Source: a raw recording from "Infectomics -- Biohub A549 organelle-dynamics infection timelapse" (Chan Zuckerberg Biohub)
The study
Live A549 human lung adenocarcinoma cells carrying fluorescent reporters were imaged over time on Mantis, a correlative label-free and light-sheet microscope, uninfected or infected with Zika or dengue virus. The collection records cell and organelle dynamics during infection.

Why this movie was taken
It is one of nine dengue fields (MOI 5) with this marker, all from well B4; nine uninfected fields from well C3 are the control. Fields of one well can overlap and are not independent replicates. Top panel: fluorescence, green = H2B (nucleus), magenta = CAAX (plasma membrane). Bottom panel: label-free phase of the same field, one plane. No channel reports which cells are infected, although the archive's general description mentions an infection biosensor. 44 frames, 27.9 min apart, from 4.5 to 24.5 h after infection (taking the archive's 'hours post perturbation' as the first frame); 0.201 µm per pixel. Fluorescence is a projection that may not span the cells' whole depth, shown with gamma 0.7 and fixed contrast; the brightest parts can saturate. Bleaching, drift and focus are uncorrected. The field was not chosen for what it shows.

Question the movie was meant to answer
Do the nuclei, plasma membrane and overall form of cells in a dengue-exposed culture change over this period, and if so how and when, compared with uninfected cells?

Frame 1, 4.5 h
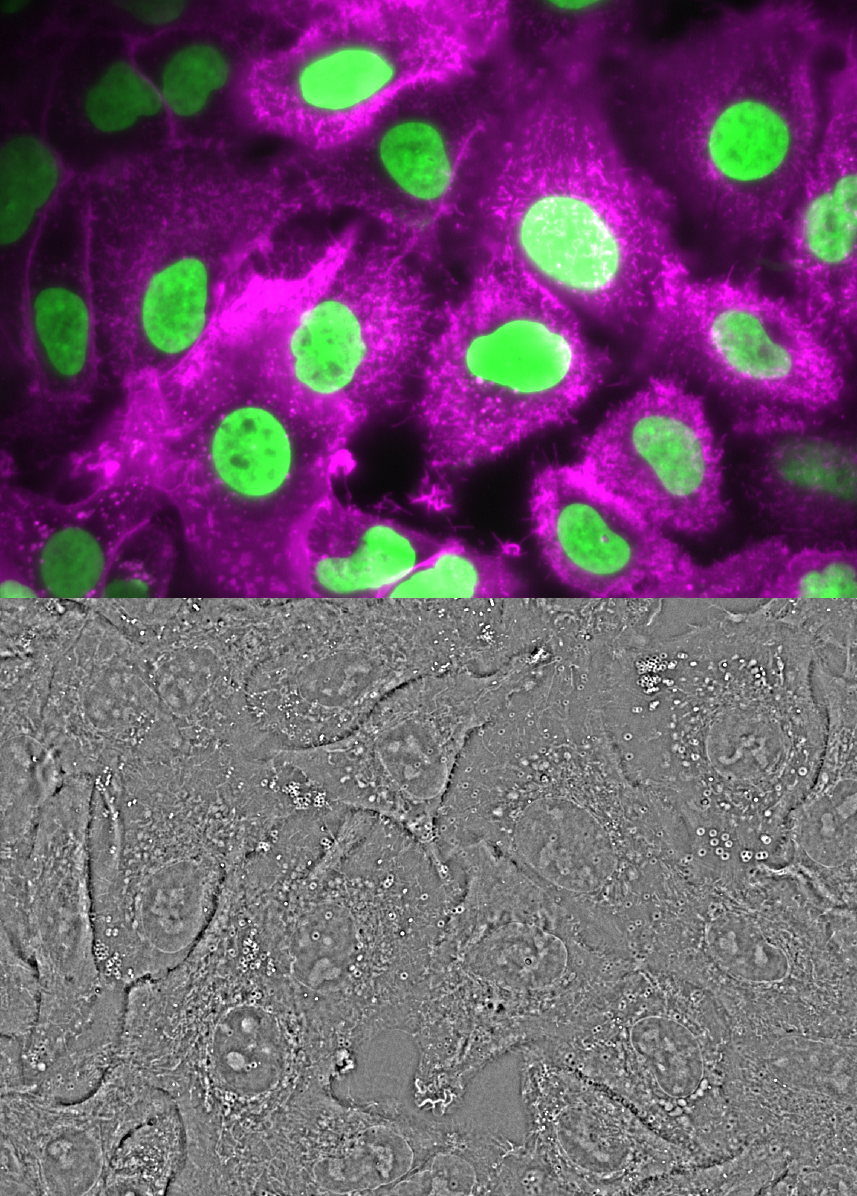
These A549 cells are an epithelial-type lung cancer line that spreads into a flat sheet, divides and crawls. H2B sits in chromatin, so it reports nuclear shape and mitosis; the CAAX lipid anchor holds its reporter mainly in the plasma membrane, with some on internal vesicles. Dengue is known to enter by endocytosis and copy its RNA on remodelled ER membranes around the nucleus, with new virus typically released from roughly 12 to 24 h. The film therefore asks whether that cytoplasmic programme eventually alters nuclei, surface or adhesion.

At 4.5 h the cells look healthy. They form a nearly continuous layer, broken by a small cell-free gap whose neighbours extend fine filopodia or retraction fibres into it. Every clearly seen nucleus is in interphase, with nucleoli that match the dense bodies in phase, although saturated H2B hides chromatin texture in the brightest nuclei. The speckled CAAX signal probably reflects microvilli and small folds, and the intense band between cells probably marks overlapping or ruffled membrane. Refractile granules near many nuclei are probably lipid droplets or vesicles.

Some nuclei are already lobed or indented, and reporter levels differ widely between cells, so neither feature alone can signal infection. Incoming genomes are probably only beginning translation and replication, and nothing here shows which cells carry them.

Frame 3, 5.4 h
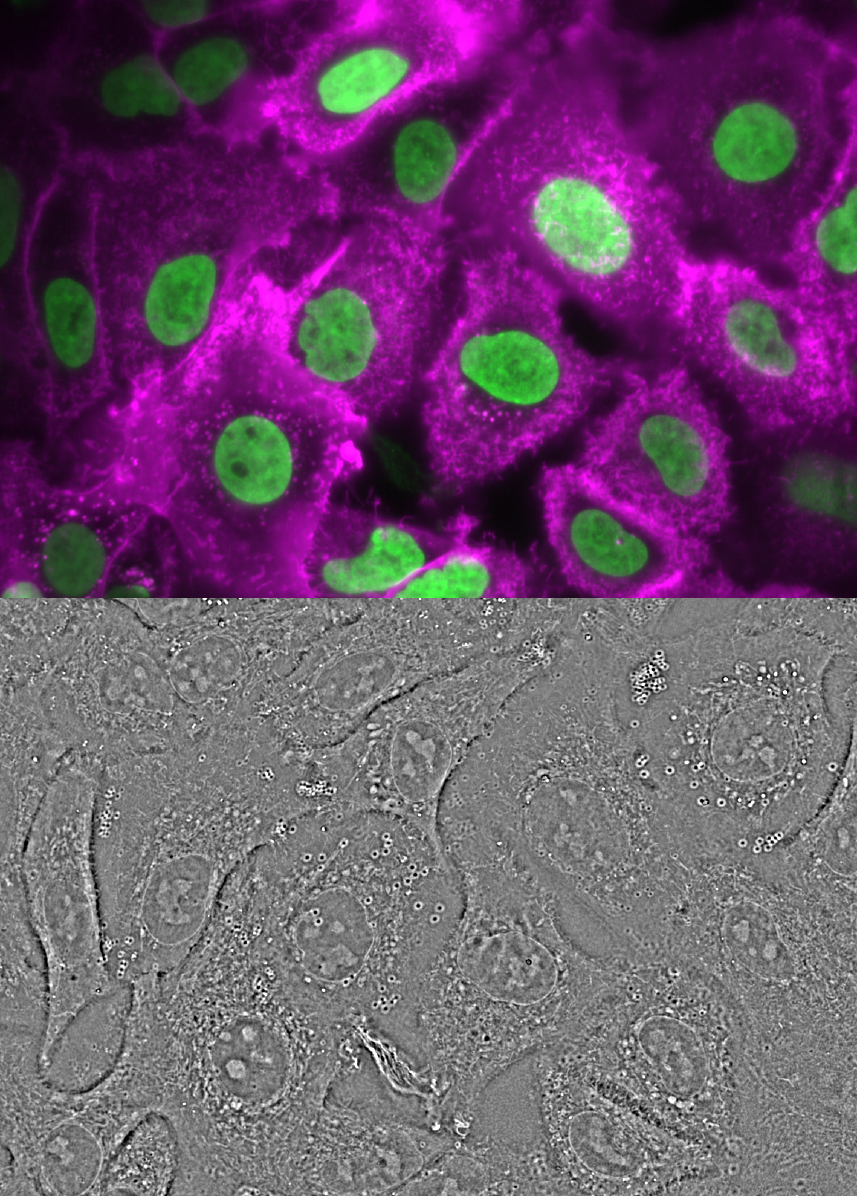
The sheet is remodelling its edges while every clearly seen nucleus stays in interphase. Between the central cell and the cells above and to its right, a narrow cleft opens progressively, with little CAAX signal and a smooth phase texture, probably because those borders are retracting faster than neighbours spread in. The intense CAAX band beside the cell with large round nucleoli breaks into spiky projections and shortens, supporting an actin-driven, ruffled overlap. Ordinary A549 motility would suffice; nothing here requires virus.

In the cell with the rounder nucleus near the sheet's far right, refractile granules gather into a loose ring around the nucleus, consistent with microtubule transport. CAAX-positive puncta persist below the central nucleus, probably endosomes.

A wrinkled body that reached the gap has little CAAX but a faint signal in the H2B channel, and it moved there from over the neighbouring cells, so it is probably loose material, not a protrusion.

H2B dims in nearly all nuclei together, by about 40% since 4.5 h. Uninfected fields lose a similar share over the same frames, so this reports bleaching rather than histone loss; as saturation eases, chromatin texture becomes visible.

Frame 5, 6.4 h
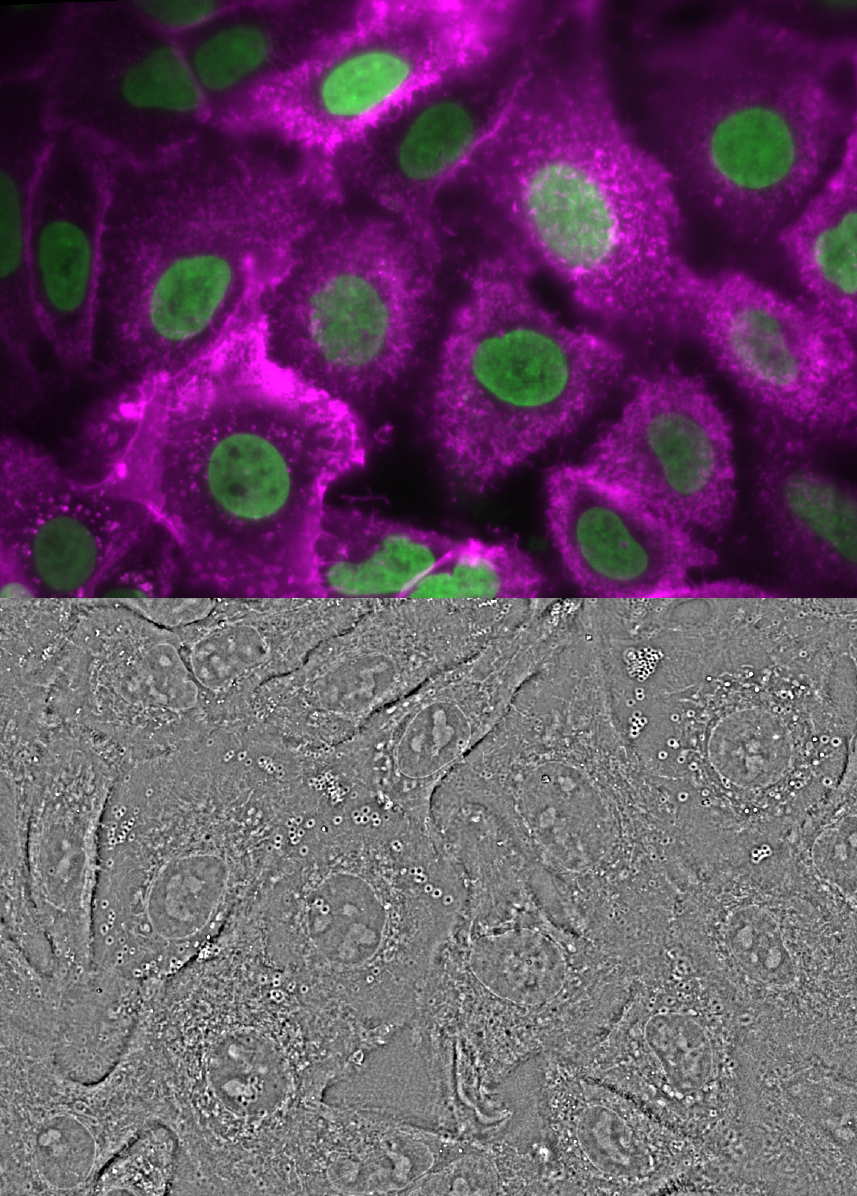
The sheet is repairing one opening while loosening at another, the normal give and take of crawling epithelial cells. The cleft beside the central cell is sharpest at 5.9 h, then narrows by 6.4 h as textured cytoplasm fills most of it. It did not keep opening, as I implied earlier, so its neighbours can still extend lamellipodia, which are probably actin-driven.

The cell with large round nucleoli withdraws the spike that lay over its neighbour and gathers intense CAAX into a ruffled margin. Where its edge meets the lower gap, a bright knob shrinks, leaving curled CAAX-positive threads, probably retraction fibres or shed membrane.

All clearly seen nuclei remain in interphase. Several show dimmer H2B under CAAX texture, and the puncta below the central nucleus fade; a focal shift toward the upper surface could explain both, so neither shows chromatin or endosome loss. The perinuclear granule ring persists. Dengue may be replicating in some cells, but no distinctive damage is visible.

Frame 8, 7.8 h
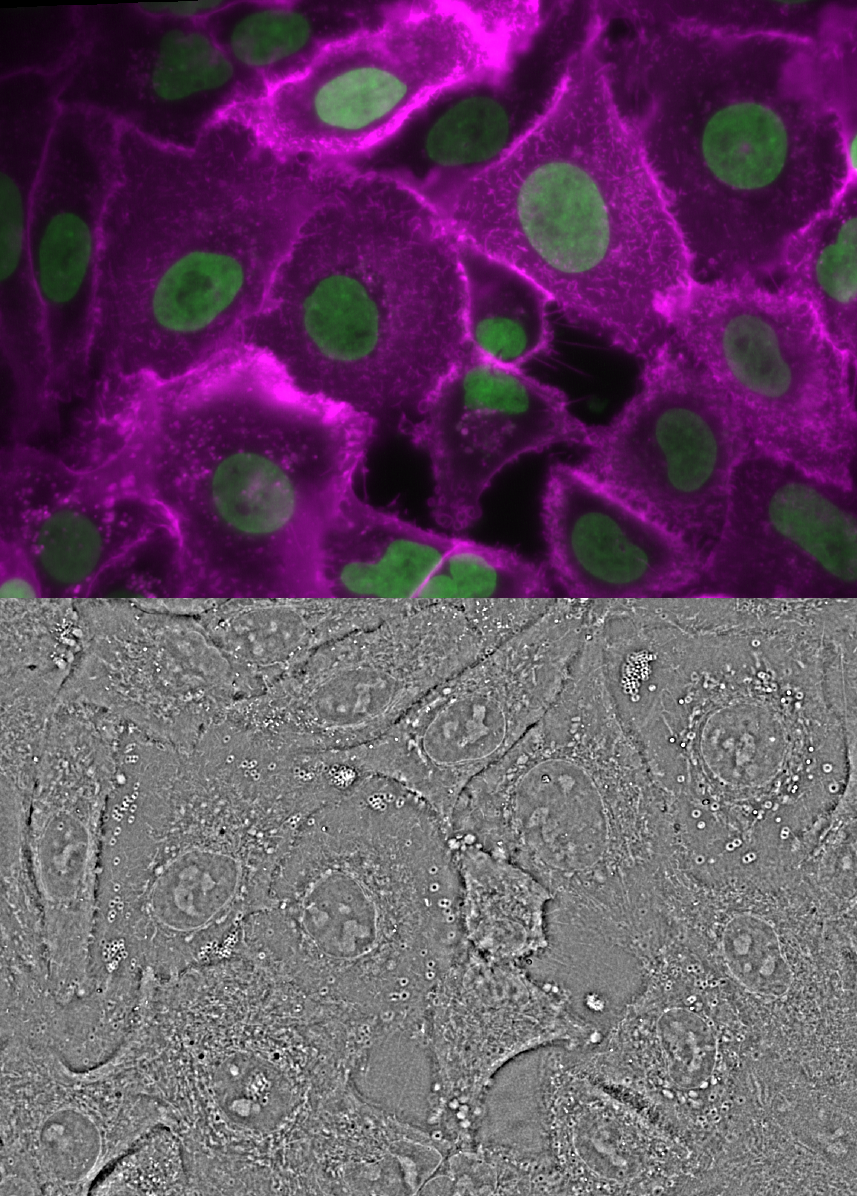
The central cell has divided, so the mitotic machinery works here, although its infection status is unknown. Its H2B turns coarse and patchy at 6.8 h, probably prophase condensation. By 7.3 h the cell has rounded up around clumped chromosomes, consistent with prometaphase or early metaphase. Rounding typically combines adhesion loss, cortical actomyosin tension and osmotic swelling. The CAAX threads radiating to its former footprint are probably retraction fibres, which guide respreading.

By 7.8 h two small, smooth nuclei lie on either side of a CAAX-rich boundary: anaphase and furrowing fell between frames. The lower daughter spreads across the gap while the upper stays compact. CAAX puncta in the lower daughter are probably endosomes or Golgi membrane.

The earlier cleft may partly have been pre-mitotic retraction, and the central nucleus may already have been entering prophase at 6.4 h. Sharper borders and less CAAX texture over other nuclei suggest a focal shift, not altered membranes.

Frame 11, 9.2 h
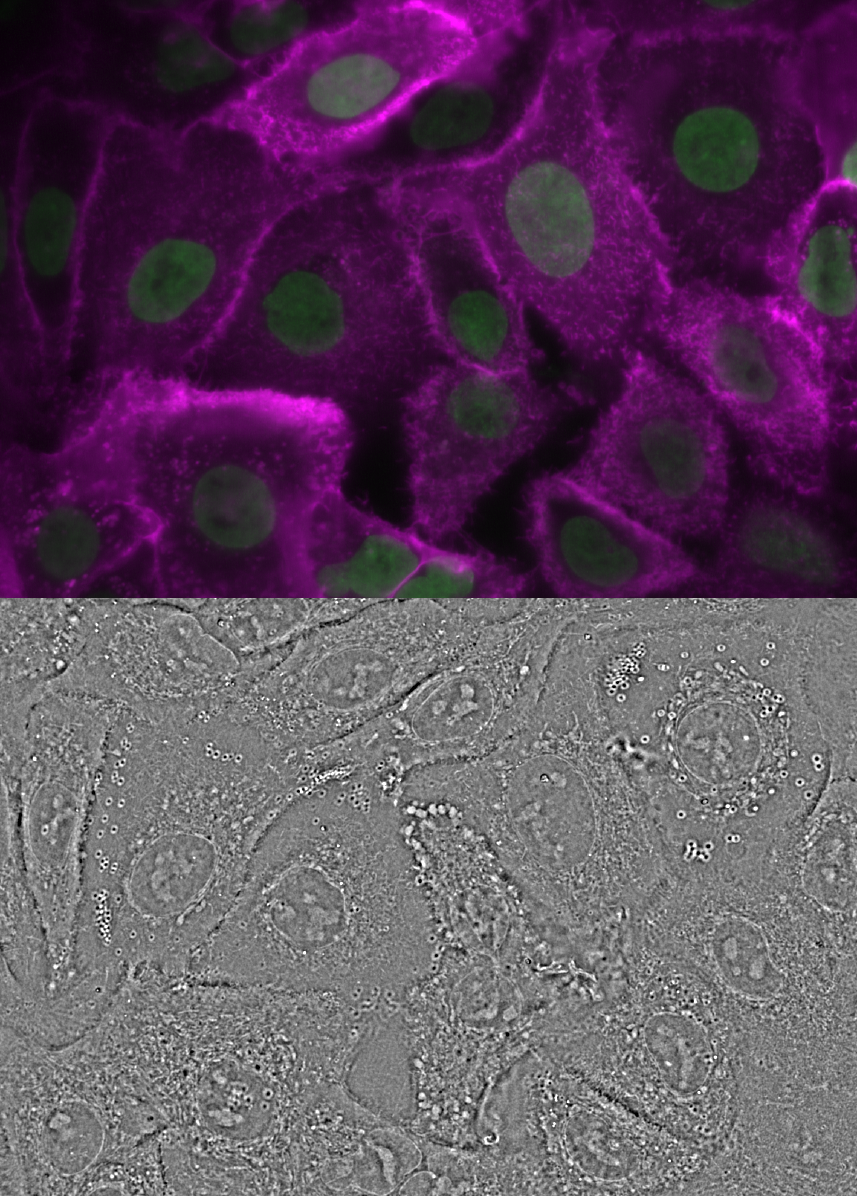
The two daughters are rebuilding interphase architecture, so at least this division has gone well beyond furrowing. Their nuclei enlarge from about 70 and 100 µm² at 7.8 h to about 130 and 150 µm² at 9.2 h, fastest before 8.7 h, as expected in early G1 when chromatin decondenses and nuclear import resumes. The upper daughter, compact earlier, now elongates between its neighbours, while the lower one broadens. The CAAX-rich boundary between them persists, but whether abscission is complete cannot be seen.

The retraction fibres disappear by 8.2 h as membrane advances into the vacated footprint. Phase shows textured material filling most of the upper-right gap, probably thin lamellae from the daughters and neighbours; CAAX still shows dark clefts there, perhaps because the fluorescence misses thin basal membrane. The brightest wrinkled streaks carry a faint signal in the H2B channel, like the loose body in the gap at 5.4 h, so part of this material is probably debris. The lower-left gap remains open. The cell with large round nucleoli smooths its spiky, CAAX-rich edge into a broad arc, suggesting a more coherent lamellipodium.

Widespread H2B dimming continues, as it does in uninfected fields, so it fits bleaching. No clear virus-specific damage appears.

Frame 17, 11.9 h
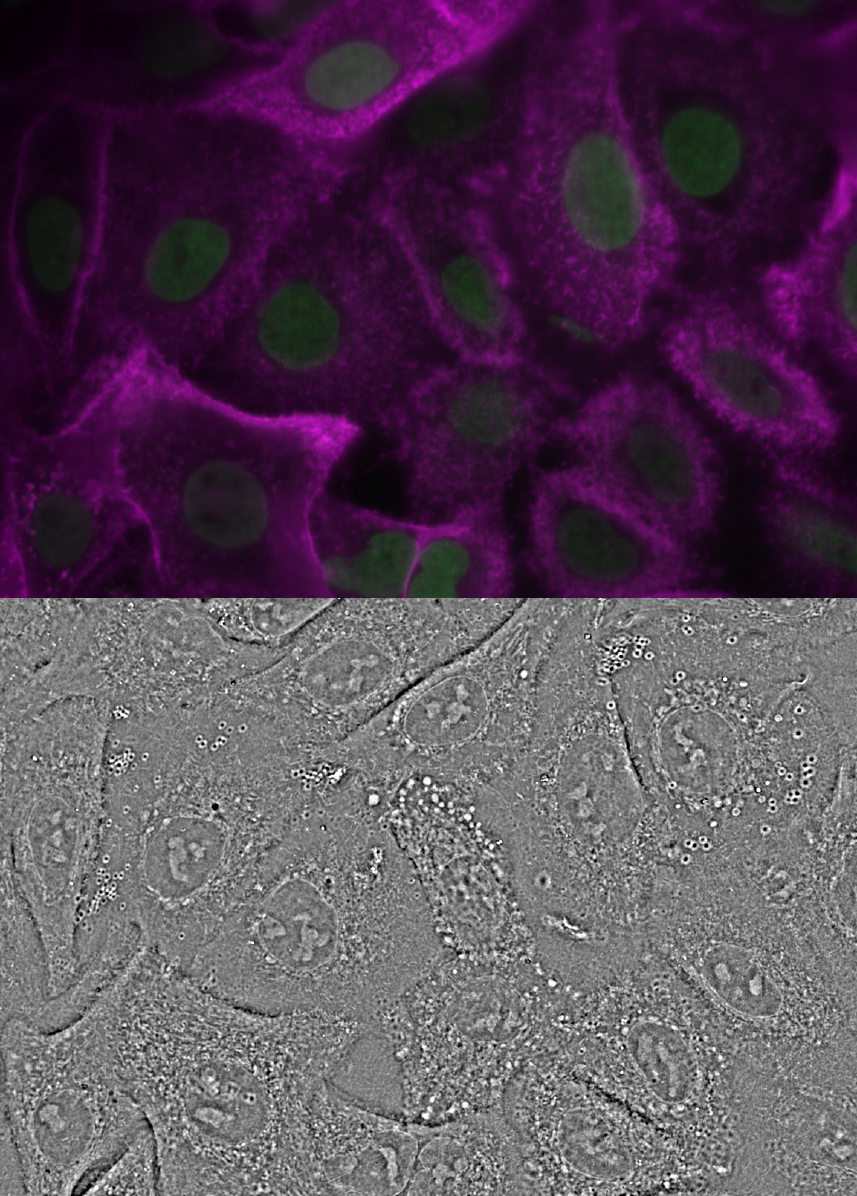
The layer is closing up around the two daughters, both still in interphase and side by side. Phase shows smooth, thin cytoplasm replacing the ruffles beside the upper daughter and textured cytoplasm filling the cleft to the right of the lower one. Dark CAAX clefts persist there, probably thin lamellae the fluorescence barely registers. The lower-left gap stays open.

In the cell with large round nucleoli, the broad leading arc becomes concave, pinned at two corners by 11.9 h. This suggests that protrusion has given way to actomyosin tension between adhesions. The granule-ring cell and its left neighbour bring their nuclear centres from about 36 µm apart at 9.2 h to 22 µm at 11.9 h, and the ring loosens as some granules lie farther out.

A small H2B-channel-positive fragment appears in the cleft at 10.1 h and shifts by 10.5 h; by 11.9 h a streak matches a refractile body farther up. No nucleus here fragments, so these are probably drifting debris, perhaps from a cell that died elsewhere. No virus-specific damage is evident.

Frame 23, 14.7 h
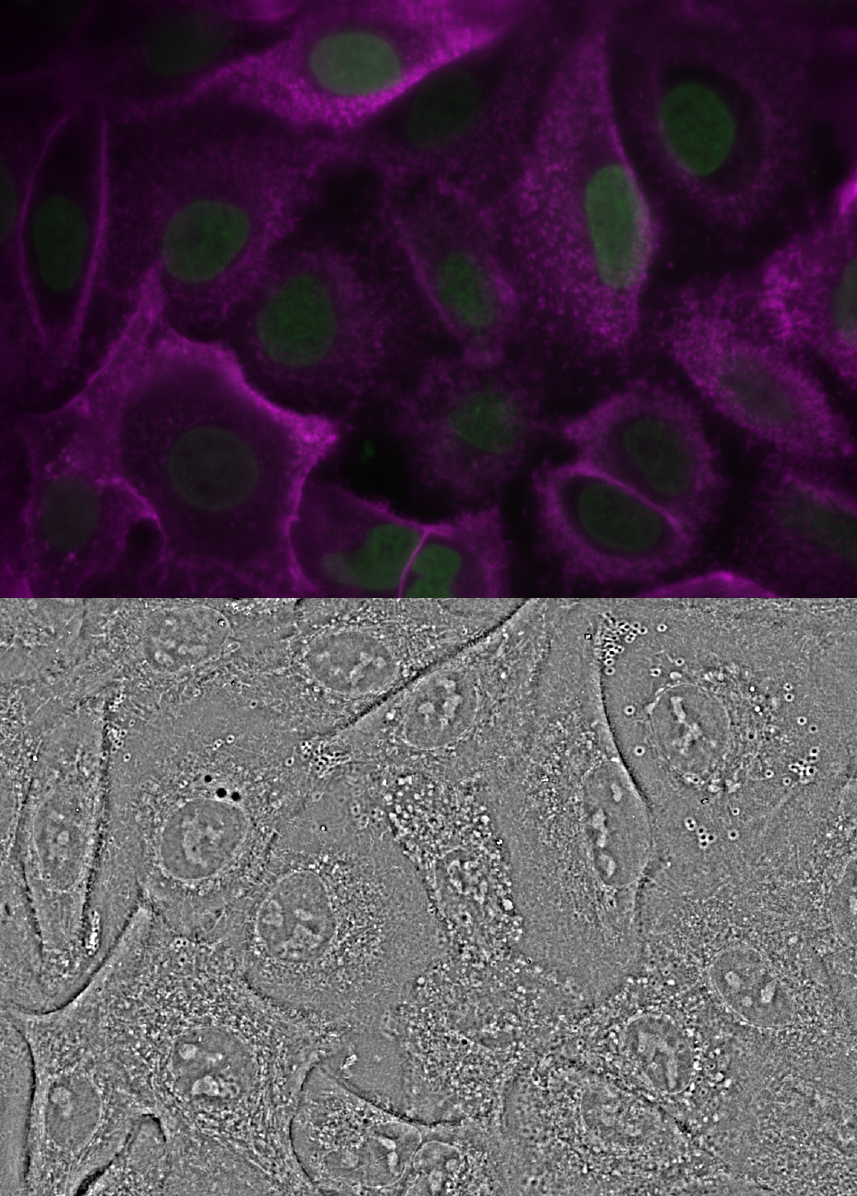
The cells are becoming more polarised as they crawl, with nuclei and granules sorting to one side of thin lamellae. To the left of the granule-ring cell, its neighbour's nucleus lengthens and slides against one margin, mostly by 13.3 h, and stays there. CAAX sharpens along that margin while smooth cytoplasm lies on the other side. This suggests a broad protruding side and a contractile edge compressing the nucleus, which could be motility without any viral effect. The granule-ring cell's own nucleus also loses its roundness and now lies to one side of a central zone with little CAAX, probably organelle-rich cytoplasm.

Left of the upper daughter, a cell shows granules gathered beside its nucleus and a smooth fan beyond them in phase. CAAX darkens there, supporting thin membrane rather than bare substrate. The cell with large round nucleoli withdraws its right corner and extends its upper one, so its adhesions are turning over under tension.

The daughters remain in interphase. A new H2B-positive speck in the lower gap lies near a small refractile body, probably more debris. Nuclei stay intact, and despite entering dengue's expected release window, no cell shows rounding or blebbing.

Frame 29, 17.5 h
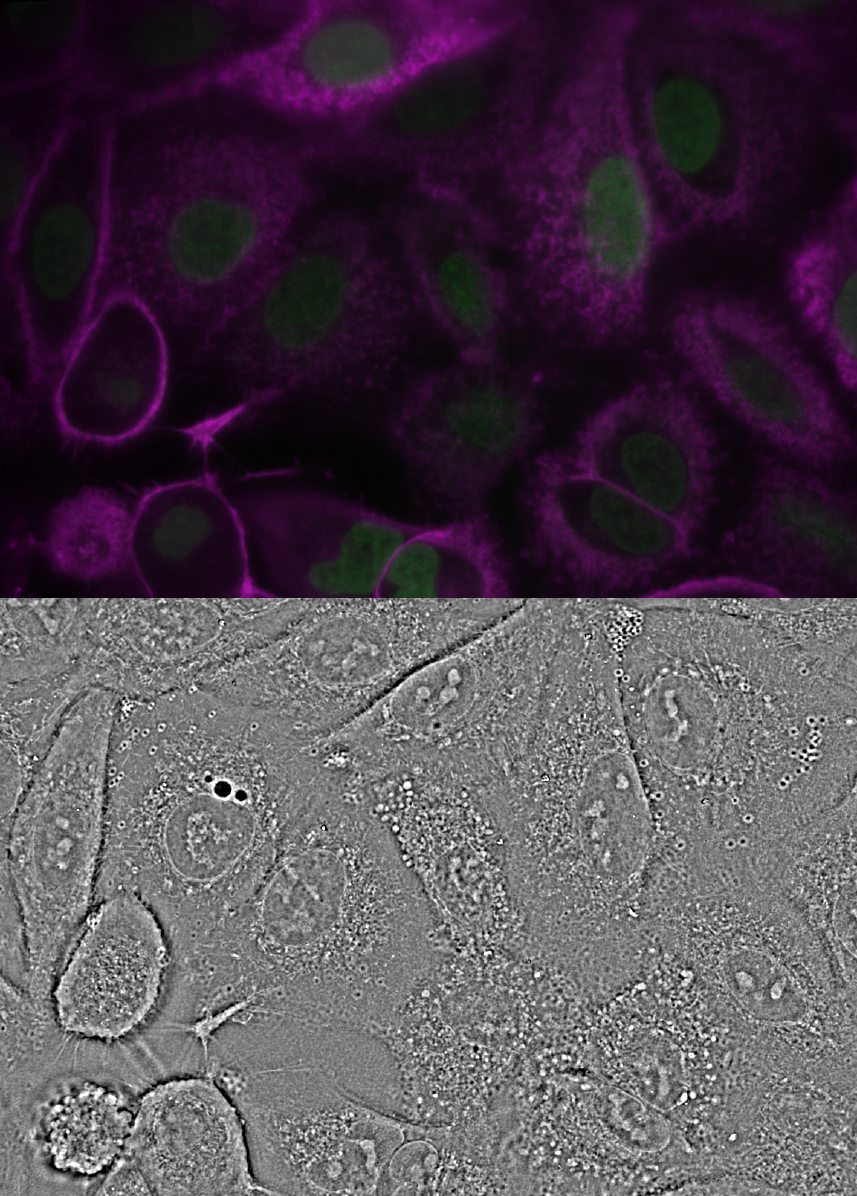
The cell with large round nucleoli divides, while its left neighbour rounds up and blebs, probably dying. At 15.2 h the dividing cell is still flat with an intact nucleus. By 15.7 h its H2B has resolved into separate condensed chromosomes and its body is pulling inward, leaving retraction fibres; by 16.1 h a deep furrow separates two lobes. So chromosome segregation was not held up for long. Both daughters reform small nuclei and move apart but stay tall and smooth-edged at 17.5 h, so respreading is incomplete. The spiky CAAX-rich remnant between them is probably membrane still anchored by adhesions. The upper nucleus looks fainter, perhaps because it is out of focus.

The neighbour is flat at 16.6 h, but by 17.1 h is a compact, blebbed body with no clear H2B nucleus. This suggests apoptosis, as actomyosin contracts a failing cortex; blebbing mitosis is less likely without visible chromosomes. Dengue could be responsible, but so could background death or loss of cell contact. Elsewhere, nuclei remain in interphase.

